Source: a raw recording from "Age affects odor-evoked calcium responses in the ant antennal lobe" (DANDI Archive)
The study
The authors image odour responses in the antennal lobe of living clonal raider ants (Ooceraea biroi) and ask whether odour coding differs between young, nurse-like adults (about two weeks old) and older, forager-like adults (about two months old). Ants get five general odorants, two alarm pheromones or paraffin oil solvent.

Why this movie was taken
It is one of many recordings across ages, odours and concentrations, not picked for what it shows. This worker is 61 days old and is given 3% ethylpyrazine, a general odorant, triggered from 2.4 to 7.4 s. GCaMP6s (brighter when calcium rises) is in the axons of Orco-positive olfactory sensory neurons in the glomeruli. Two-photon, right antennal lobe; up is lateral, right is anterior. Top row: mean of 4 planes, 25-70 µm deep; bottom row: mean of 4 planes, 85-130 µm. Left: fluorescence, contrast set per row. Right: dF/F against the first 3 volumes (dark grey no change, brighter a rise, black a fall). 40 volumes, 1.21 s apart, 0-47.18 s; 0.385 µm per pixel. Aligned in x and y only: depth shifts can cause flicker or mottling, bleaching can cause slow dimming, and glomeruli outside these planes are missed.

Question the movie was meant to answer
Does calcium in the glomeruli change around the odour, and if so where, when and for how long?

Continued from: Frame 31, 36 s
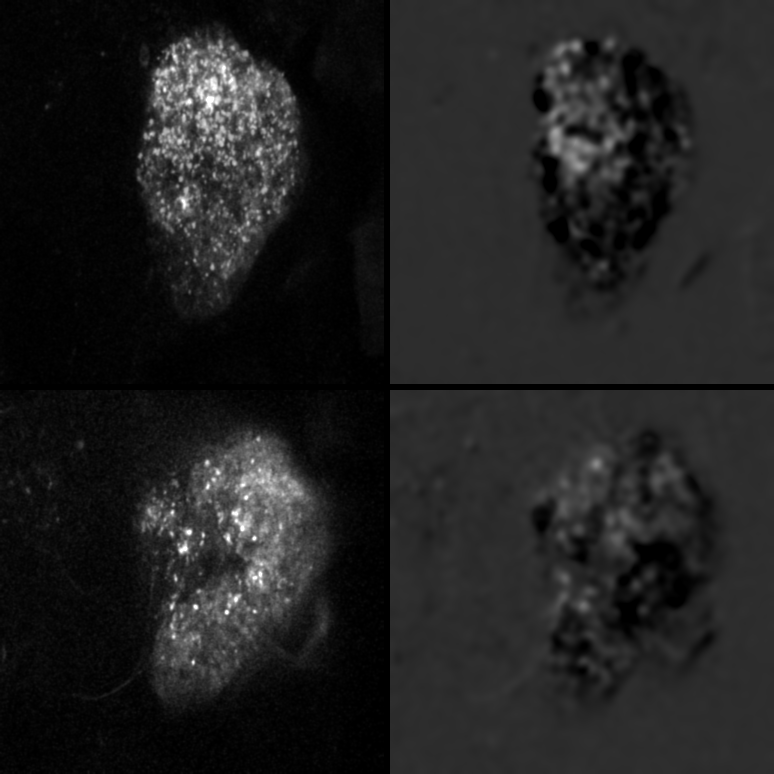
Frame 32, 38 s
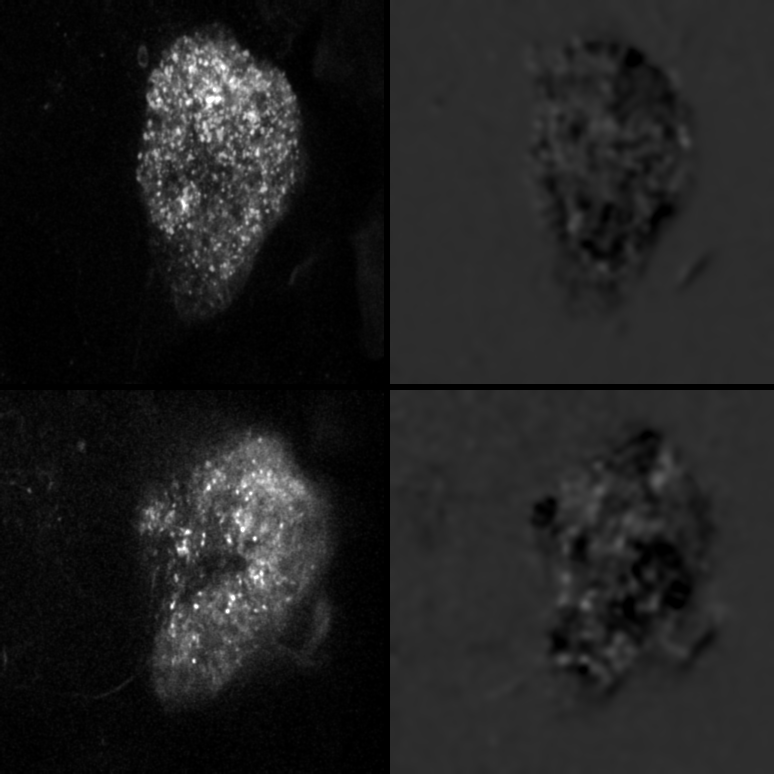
The superficial sensory axons return close to their baseline pattern within one volume, 30 s after the trigger ended, and still show no response to ethylpyrazine. The posterior patch disappears together with most of the strong losses around it, as it did at about 15 s. Terminals clearing calcium would dim the patch but would not restore their neighbours at the same moment, so the brain has most likely moved back towards its starting depth. The streak beside the lobe also becomes visible again, although it remains below baseline.

The deep planes recover less. The loss anterior to the core breaks up but persists, the posterior cluster stays reduced, and loss is marked at the lateral tip. This uneven recovery fits the tilt I suggested at 36 s, or tissue moving while the planes were scanned in turn. The anterolateral glomerulus keeps a small rise of about 16%, roughly half its plateau, which fits a response that is fading but not over.

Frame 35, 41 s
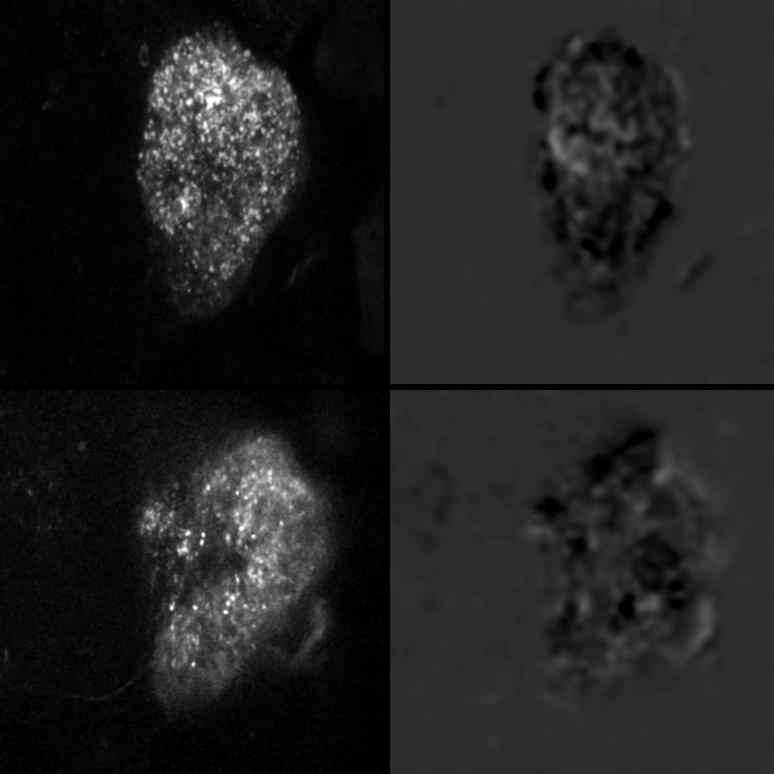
The ethylpyrazine response has shrunk to a weak residue: calcium in the deep anterolateral glomerulus stays near 17% above rest from 39 to 41 s, 31 to 34 s after the trigger ended. A level this steady while its surroundings change suggests slow clearance of a lasting input, although depth movement could account for part of it.

The brain probably shifts again. The superficial axons stay merely mottled through 40 s, when the streak beside the lobe rises above baseline. By 41 s the posterior patch is back, losses line the posterior and lateral edges, and the streak has turned dark. The same pairing ended at about 15 s, so the patch seems to follow the brain's position rather than odour.

In the deep planes, the posterior cluster partly recovers at 40 s and drops again by 41 s, as losses spread along the posterolateral edge and the anteromedial loop brightens. The loss anterior to the core, steady through 40 s, eases at the same step. Opposite changes at different borders again fit tilt or depth movement better than inhibition or renewed input.

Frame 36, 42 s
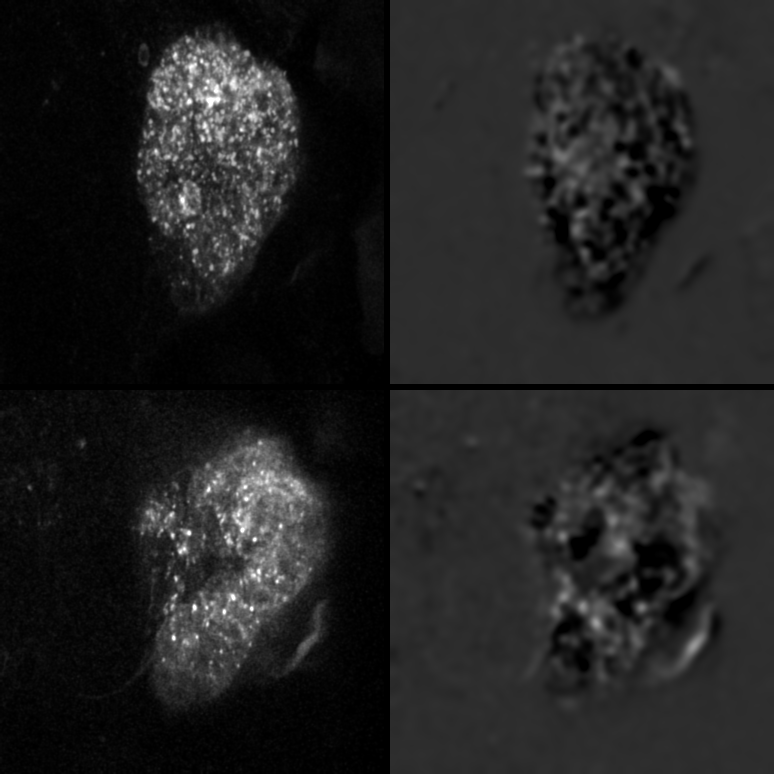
The brain has probably made another large excursion at 42 s, like the one at 35 s, 35 s after the trigger ended, and it hides what remains of the ethylpyrazine response. In the deep planes, the streak beside the lobe again sharpens into a crisp band and the fine posteromedial neurite shows against its surroundings, while the superficial planes lose axons at the medial tip. That combination again suggests a sink or tilt towards shallower tissue.

Deep losses deepen anterior to the core, and a new one opens posterior to it where the unlabelled gap widens. Presynaptic inhibition could lower calcium there but would not reshape the gap. The deep anterolateral glomerulus is no brighter than at 41 s, while scattered puncta and a diffuse anterior rim have risen around it, so no fresh sensory input is evident.

The superficial posterior patch mostly dissolves into speckle although the streak there stays dark, so the patch and streak are less tightly paired than I implied at 41 s.

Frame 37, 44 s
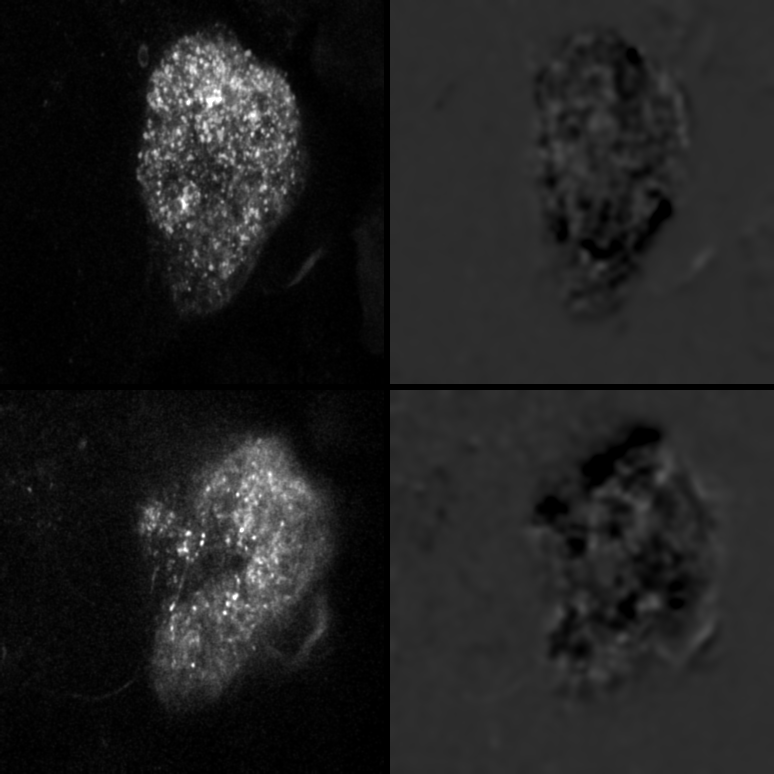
The ethylpyrazine response is nearly spent 36 s after the trigger ended: with the lobe closer to its baseline depth again, the deep anterolateral glomerulus stands only about 10% above rest, a third of its plateau. The brain has most likely rocked back from its 42 s excursion within one volume. In the superficial planes, labelled axons partly refill the medial tip, most speckled losses ease and the streak beside the lobe returns slightly above baseline. The deep planes lose the crisp version of that streak to a fainter loop, as they did after the 35 s excursion.

The large deep losses anterior and posterior to the core shrink in the same step. Recovery from presynaptic inhibition could restore terminal calcium, but would not move the streak between depths. The scattered rises collapse too, so they were probably displaced axons rather than firing.

Recovery is again uneven: a band of loss opens along the deep posterolateral edge, the posterior cluster stays reduced, and superficial axons near the medial end remain below baseline. A residual tilt fits best.

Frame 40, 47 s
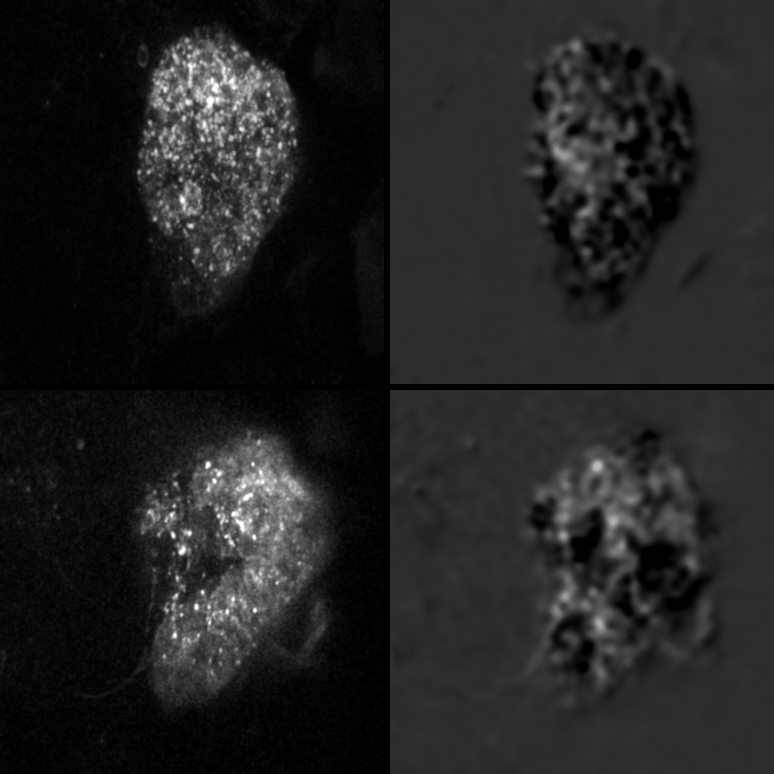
The recording ends with the ethylpyrazine response almost gone, 38 to 40 s after the trigger ended. The deep anterolateral glomerulus is about 10-12% above rest at 45 to 46 s. The superficial axons stay near baseline through 46 s, and the deep posterolateral loss recedes while losses gather anterior to the core.

By 47 s the brain has probably shifted again. The superficial planes lose the medial tip and the streak beside the lobe, and the posterior patch returns amid speckled losses. Deep puncta brighten widely, refilling the gap beside the posterior cluster as unlabelled spaces open on both sides of the core. Widespread spontaneous firing could raise terminal calcium, but would not rearrange those spaces. The deep streak does not sharpen as at 35 and 42 s, so this movement probably differs in extent or tilt.

Over the whole movie, one deep glomerulus gives the response: it starts rising at about 8 s, holds a plateau near 30% from about 13 to 28 s and decays to the end. The weak deep posterior rise near 7 s does not qualify, because the same edge brightens more strongly at 33, 35 and 47 s with the movement.

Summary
Olfactory sensory neurons carry odour signals from the antenna into antennal-lobe glomeruli, where spikes admit calcium and trigger transmitter release. GCaMP6s in Orco-positive axons reports this input. Before odour, the superficial lobe was densely filled with labelled axons, while deeper axons surrounded an unlabelled core. One small deep anterolateral glomerulus, or part of one, then responded to ethylpyrazine (trigger 2.4-7.4 s). Its calcium began to rise at about 8 s, levelled near 30% above rest from about 13 to 28 s with a peak of about 34% at 21-22 s, had fallen to about half by 34-38 s and was near 10% at 44-46 s. Movement in depth surrounded this signal, with larger excursions at 21, 35, 42 and 47 s and partial returns between. It produced the superficial posterior patch, the weak deep posterior rise near 7 s and most speckled losses. Faint beaded neurites posterior to the lobe also brightened during and just after the odour.

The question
Yes: calcium changes after the odour, in one place and for a long time. The rise lies near the deep anterolateral edge, is about 7-8 µm across at half height, starts about 6 s after the trigger and lasts to the end, weakening. The delay is plausible for this delivery: 48% ethanol in another ant raises calcium only from about 7 s. The same spot responds with a similar delay in another ethylpyrazine recording from this ant, and a comparable anterolateral spot does in two other 61-day-old ants. This ant's ethanol recording shows no such delayed rise there, though a depth jump at odour onset weakens that comparison. The superficial patch does not qualify: it is gone at 15 and 38 s and returns with losses at 31-36, 41 and 47 s. The deep posterior rise does not either, as it recurs more strongly at 33, 35 and 47 s. No other glomerulus in these planes responded clearly; weak responses, or ones outside them, cannot be excluded. I had no solvent trial for comparison.

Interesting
First, the response outlasts the trigger by more than 30 s, although GCaMP6s releases calcium within about a second (PMC5138832). Lingering odour or prolonged receptor-neuron firing could sustain it; fly receptor neurons fire for several seconds after a strong pulse (PMC4994068). I am confident of the duration, not its cause. Measuring odour at the antenna with a photoionisation detector while recording sensillum spikes would separate these.

Second, beaded neurites posterior to the lobe brighten from the odour period, peak near 8-11 s and fade by about 18 s. They also brighten with ethanol in this ant, so they may report air flow, arousal or any odour, or a small movement. Clean-air trials and tracing would show what they are.

Third, the lobe seems to revisit similar displaced positions: at 31 and 47 s it shows similar superficial loss patterns, while 38 s is nearer baseline. Muscle contraction or haemolymph pumping could drive this. I am fairly confident of movement, but not of its cause. Fast volumetric imaging with a calcium-insensitive marker and muscle recording would test it.

